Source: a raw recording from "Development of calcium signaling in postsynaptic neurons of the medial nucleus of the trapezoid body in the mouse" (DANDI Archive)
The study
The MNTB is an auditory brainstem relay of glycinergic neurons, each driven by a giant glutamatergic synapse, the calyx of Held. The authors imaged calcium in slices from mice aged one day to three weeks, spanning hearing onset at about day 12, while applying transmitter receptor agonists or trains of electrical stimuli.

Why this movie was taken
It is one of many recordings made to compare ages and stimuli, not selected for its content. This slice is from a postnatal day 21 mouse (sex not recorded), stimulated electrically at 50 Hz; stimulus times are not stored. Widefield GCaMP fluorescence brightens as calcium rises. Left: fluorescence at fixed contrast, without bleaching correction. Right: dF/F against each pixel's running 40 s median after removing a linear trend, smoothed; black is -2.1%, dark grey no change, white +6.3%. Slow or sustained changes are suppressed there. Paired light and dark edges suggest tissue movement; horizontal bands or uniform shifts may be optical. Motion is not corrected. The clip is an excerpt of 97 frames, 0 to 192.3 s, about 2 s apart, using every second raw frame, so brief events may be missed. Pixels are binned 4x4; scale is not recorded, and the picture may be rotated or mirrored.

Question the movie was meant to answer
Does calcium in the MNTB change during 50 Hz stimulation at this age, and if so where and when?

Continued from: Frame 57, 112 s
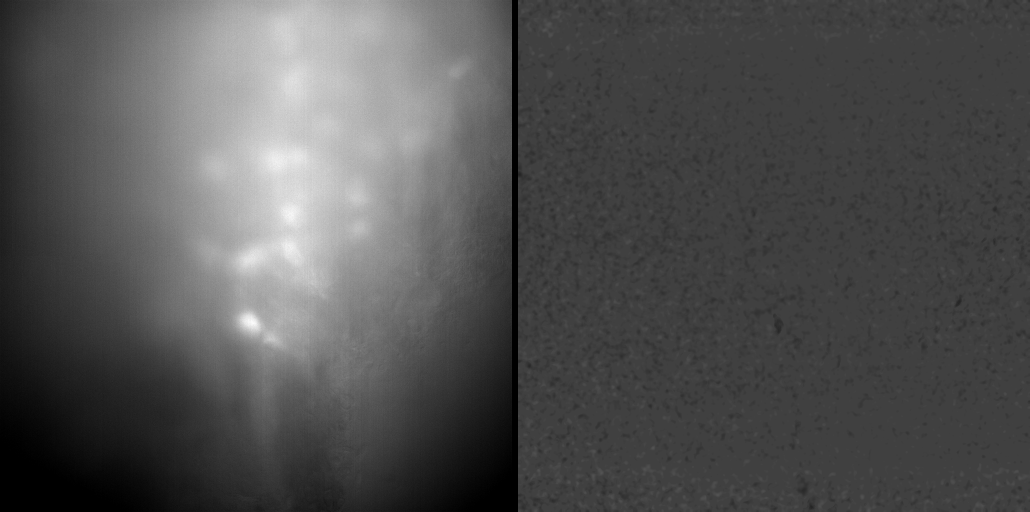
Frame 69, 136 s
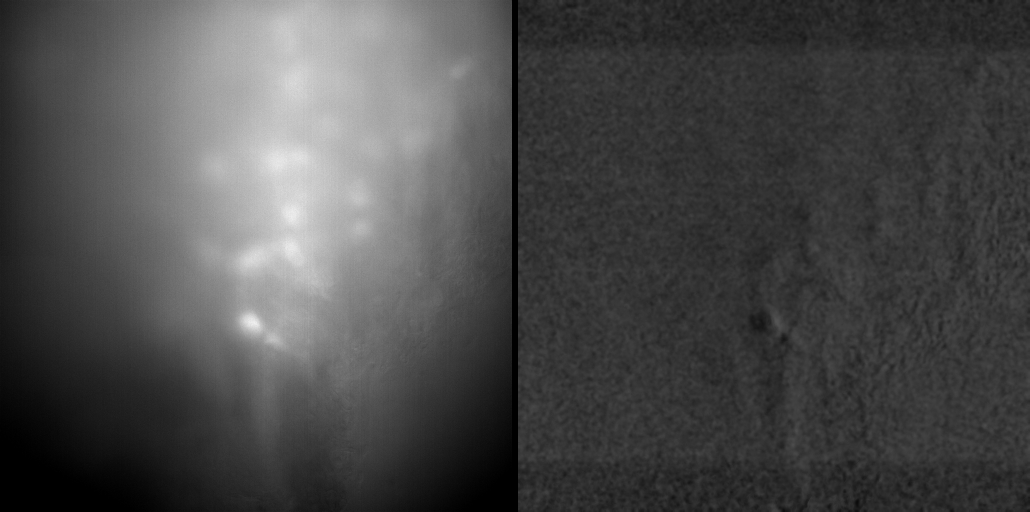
The principal neurons show no further convincing calcium rise through 136 s; the clearest event is another shift of the slice. At 116 to 120 s the brightest soma carries a small dark edge facing its neighbour, which almost disappears at 124 s. By 126 s the dark side has swapped to its outer flank, with a light edge toward the neighbour by 128 s. This grows to 132 s, then weakens. The soma pair above, the fibre-like strip and the fibre-rich tissue develop relief together as the tissue moves toward the fibre-rich side. Calyces driving separate neurons would not produce this shared displacement, so the light edge is probably not calcium entry.

Much of the field also dips at 132 s, including poorly labelled tissue, which points to light or focus rather than calcium clearance. The central somata show no rise at 124 s, when their background is nearly even. The uppermost soma lies in or near a shifting band for most of this interval, but compared only with tissue in the same band it does not rise again, and neither does the upper central cell that brightened with it at 94 to 98 s. A second train that loaded them as strongly should have been detectable.

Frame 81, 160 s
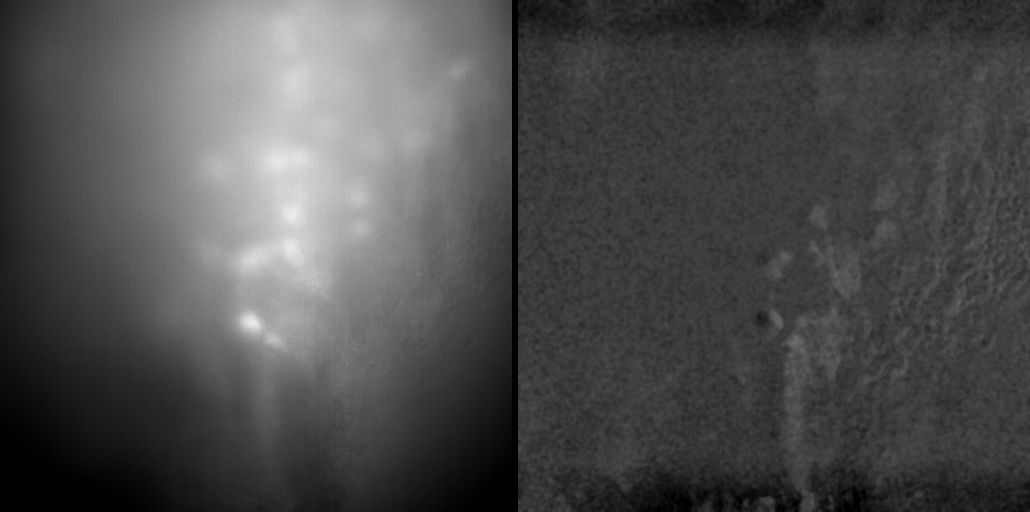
The slice steps toward the fibre-rich tissue between 148 and 150 s and stays there, and this explains most of the brightening around the lower neurons. They are quiet from 140 to 148 s apart from a weak paired edge on the brightest soma. By 150 to 152 s light patches mark the lower central soma, the pair beside it, the soma pair above the brightest cell, nearby neuropil and the fibre-like strip, and they sharpen to 160 s while the cell-poor background returns to baseline. A train recruiting several calyces could raise calcium in axons, neuropil and somata like this.

Movement accounts for it better. The patches sit toward the same side of their cells, the side facing the fibre-rich tissue, where relief grows in parallel, and the brightest soma's edge swaps at the same time, becoming dark on its outer flank. When the outlines are brought back into register, none of these somata, nor the strip, is brighter against its surroundings than before. The two upper cells that brightened at 94 to 98 s did keep an excess under the same comparison. Those cells stay quiet now. A change in diffuse neuropil calcium too small to separate from refocusing cannot be excluded.

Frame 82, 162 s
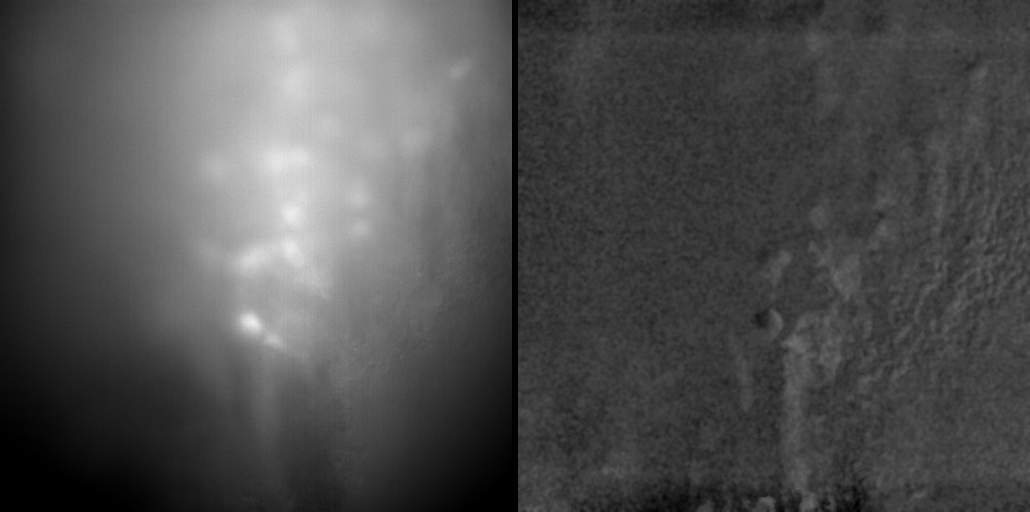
The lower neurons still carry the pattern of a displaced slice, and no new soma or group of calyces joins in. The soma pair above the brightest cell gains a dark patch on its outer flank beside the persisting light one, and the pair nearer the fibre-rich tissue loses much of its light signal as small dark spots appear. Such dark partners are expected of shifted or refocused outlines, not of cells taking up calcium. The brightest soma agrees: its light edge narrows to a crescent facing its neighbour while the dark flank broadens.

The fibre-like strip and the neuropil at its upper end stay light, and a fainter parallel streak appears beside the strip. Sustained axonal calcium cannot be excluded, but relief in the fibre-rich tissue persists too, so continued displacement is likelier. The upper central somata remain quiet against a slightly dimmer background shared with cell-poor tissue.

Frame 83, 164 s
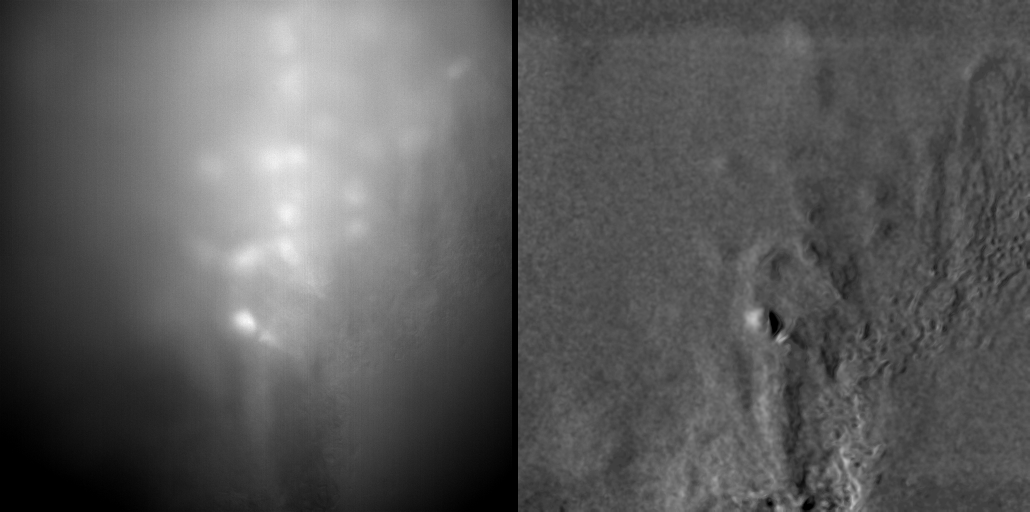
The slice jolts sideways between 162 and 164 s, and the principal neurons are carried along without a clear calcium response. In raw fluorescence the brightest soma moves about a quarter of its own width away from the fibre-rich tissue, and the central somata above it and the elongated structure shift the same way by less, so the tissue deforms as well as slides. The brightest soma therefore turns strongly light on its outer flank and below the display range facing its neighbour, the reverse of 162 s. The soma pair, the fibre-like strip and the fibre-rich tissue gain relief at the same moment.

Even allowing for the shift, the brightest soma and one member of the upper central pair gain about 1% over their surroundings, while the pair nearer the fibre-rich tissue loses a little. Opposite changes arriving with the jolt suggest that the slice tilted or refocused, although calcium entry into single cells cannot be excluded. Neuropil and somata that were light from 152 to 162 s now carry dark patches, as expected if the earlier displacement was undone and overshot.

Bath flow, contact with an electrode or a knock could cause this; it does not time the stimulus. A small calcium rise could be hidden beneath it.

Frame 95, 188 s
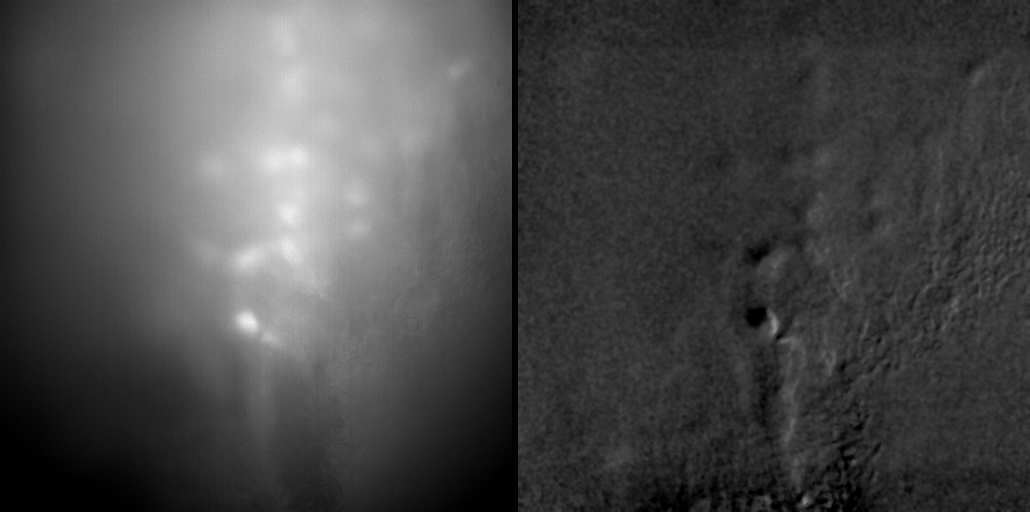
The slice relaxes slowly after its jolt, and the principal neurons show no separable calcium response. The displacement was not finished at 164 s: by 168 s the brightest soma, the soma pair above it, the central somata, the fibre-like strip and the fibre-rich tissue all carry stronger light and dark relief, which fades together through 176 s. A fast onset with a slow decline resembles a GCaMP transient. However, calcium clearance should dim whole cells toward baseline, whereas here the paired edges fade together and then reverse by 182 s, as outlines shift back toward the fibre-rich tissue. By 188 s the brightest soma has recovered a little over half of its displacement. Elastic recoil or bath flow could do this; the cause is unknown.

The nearly blank field at 180 s is the slice passing through its running-median position, so it says little about silence. One member of the upper central pair, brighter since the jolt, holds that gain through 188 s while the slice relaxes. A lasting focus change would do this, and sustained calcium is less likely. At 188 s the brightest soma's dark outer flank and light crescent persist, and cell-poor tissue dims too. A small calcium rise under the 168 s peak cannot be excluded.

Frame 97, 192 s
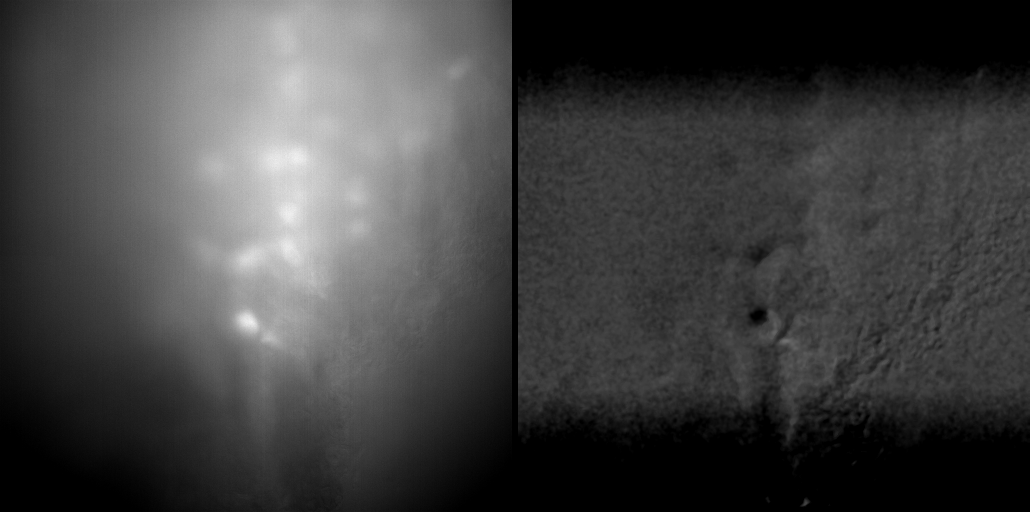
The principal neurons end the clip without a convincing new calcium response. The brightest soma's dark outer flank shrinks and its light crescent fades steadily from 188 to 192 s, while the soma pair above it, the fibre-like strip and the fibre-rich tissue lose relief together. The slice hardly moves over these seconds and has not regained its position from before the jolt, so the fading fits the running median catching up with the tissue better than one cell restoring its calcium. At 190 s the central and uppermost somata show only weak relief on a nearly even background. By 192 s the outer tissue falls below the display range whether labelled or not, so the uppermost somata are hidden again, probably for optical reasons.

Over the whole excerpt, the uppermost soma at 92 to 98 s is the best candidate response, with one upper central cell and a diffuse haze as weaker partners. The other cells' silence does not show that their mature synapses failed: axons may not have been recruited, or strongly buffered, brief transients may have escaped sampling and the movement-limited signal.

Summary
MNTB principal neurons are glycinergic relay cells, each driven by one calyx of Held. Glutamate from the calyx makes the neuron spike, and calcium enters mainly through voltage-gated channels. From other work, Kv3-family potassium channels keep their spikes narrow (PMC13314488), and small NMDA currents and strong buffering are expected to keep somatic calcium transients small by three weeks.

Here about a dozen GCaMP-bright somata lie in a column beside fibre-rich tissue. Most show no convincing calcium rise from 0 to 192 s. The uppermost soma is the exception: it brightens from 92 s, peaks at 96 s about 0.4% above its surroundings and has mostly faded by 106 s. One upper central cell rises with it, and a diffuse haze covers much of the field. Light patches from 150 to 162 s follow a step of the slice toward the fibre-rich tissue and disappear as whole-cell changes once the outlines are realigned. The slice jolts the other way by 164 s, shifts further by 168 s, then partly relaxes; the brightest soma's edges reverse by 182 s. Broad bands, as at 0, 36 and 62 s, cross labelled and unlabelled tissue alike, so they are probably optical.

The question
Probably yes, but weakly and in few cells: the best candidate for a response to 50 Hz stimulation is the uppermost soma at 92 to 98 s, with one member of the upper central pair. The time course spans several frames, both rises survive allowing for tissue shifts, and two other slices recorded over the same stretch also brighten from about 92 s. It is not proven. Stimulus times are not stored, a further recording from a week-old mouse brightens on a different schedule, and both cells also brighten when the jolt changes the focus, so refocusing could contribute. The haze is ambiguous. It extends into poorly labelled tissue, but so does the much larger signal of the week-old slice at 92 to 96 s, where most somata did not stand out from the tissue around them. Somata matching their surroundings here, as at 40, 48 and 64 s, are therefore only moderate evidence of silence. With 2 s sampling, movement and suppression of sustained signals, the quiet of the other cells does not show that the mature synapse failed.

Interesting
1. One soma stays far brighter than its neighbours and seems to continue into a short process. It also fades by nearly 3% relative to its surroundings from 0 to 162 s, more than the dimmer somata. It could express more GCaMP and bleach, lie shallower and drift in focus, or hold high calcium after slicing injury. I am sure of the brightness and the fading, not the cause. A calcium-insensitive co-label, a viability dye and calibration with ionophore would separate these.

2. In raw fluorescence, one member of the upper central soma pair gains on its partner at 164 to 166 s and stays brighter to 192 s. The step comes with the jolt, so refocusing is likelier than calcium loading; confidence is moderate. This is the same cell that rose at 94 to 98 s, which weakens that rise as evidence. Motion-corrected, ratiometric imaging in a z-stack would test it.

3. Apart from 92 to 98 s, no group of neurons shows calcium activity that can be separated from movement. Cut inputs, maturity or strong buffering could explain this. Confidence is moderate for large, lasting events and low for brief ones. Fast imaging with cell-attached recording and stored stimulus times, repeated with glutamate receptors blocked, would tell evoked calcium from movement and silent cells from undetected spikes.

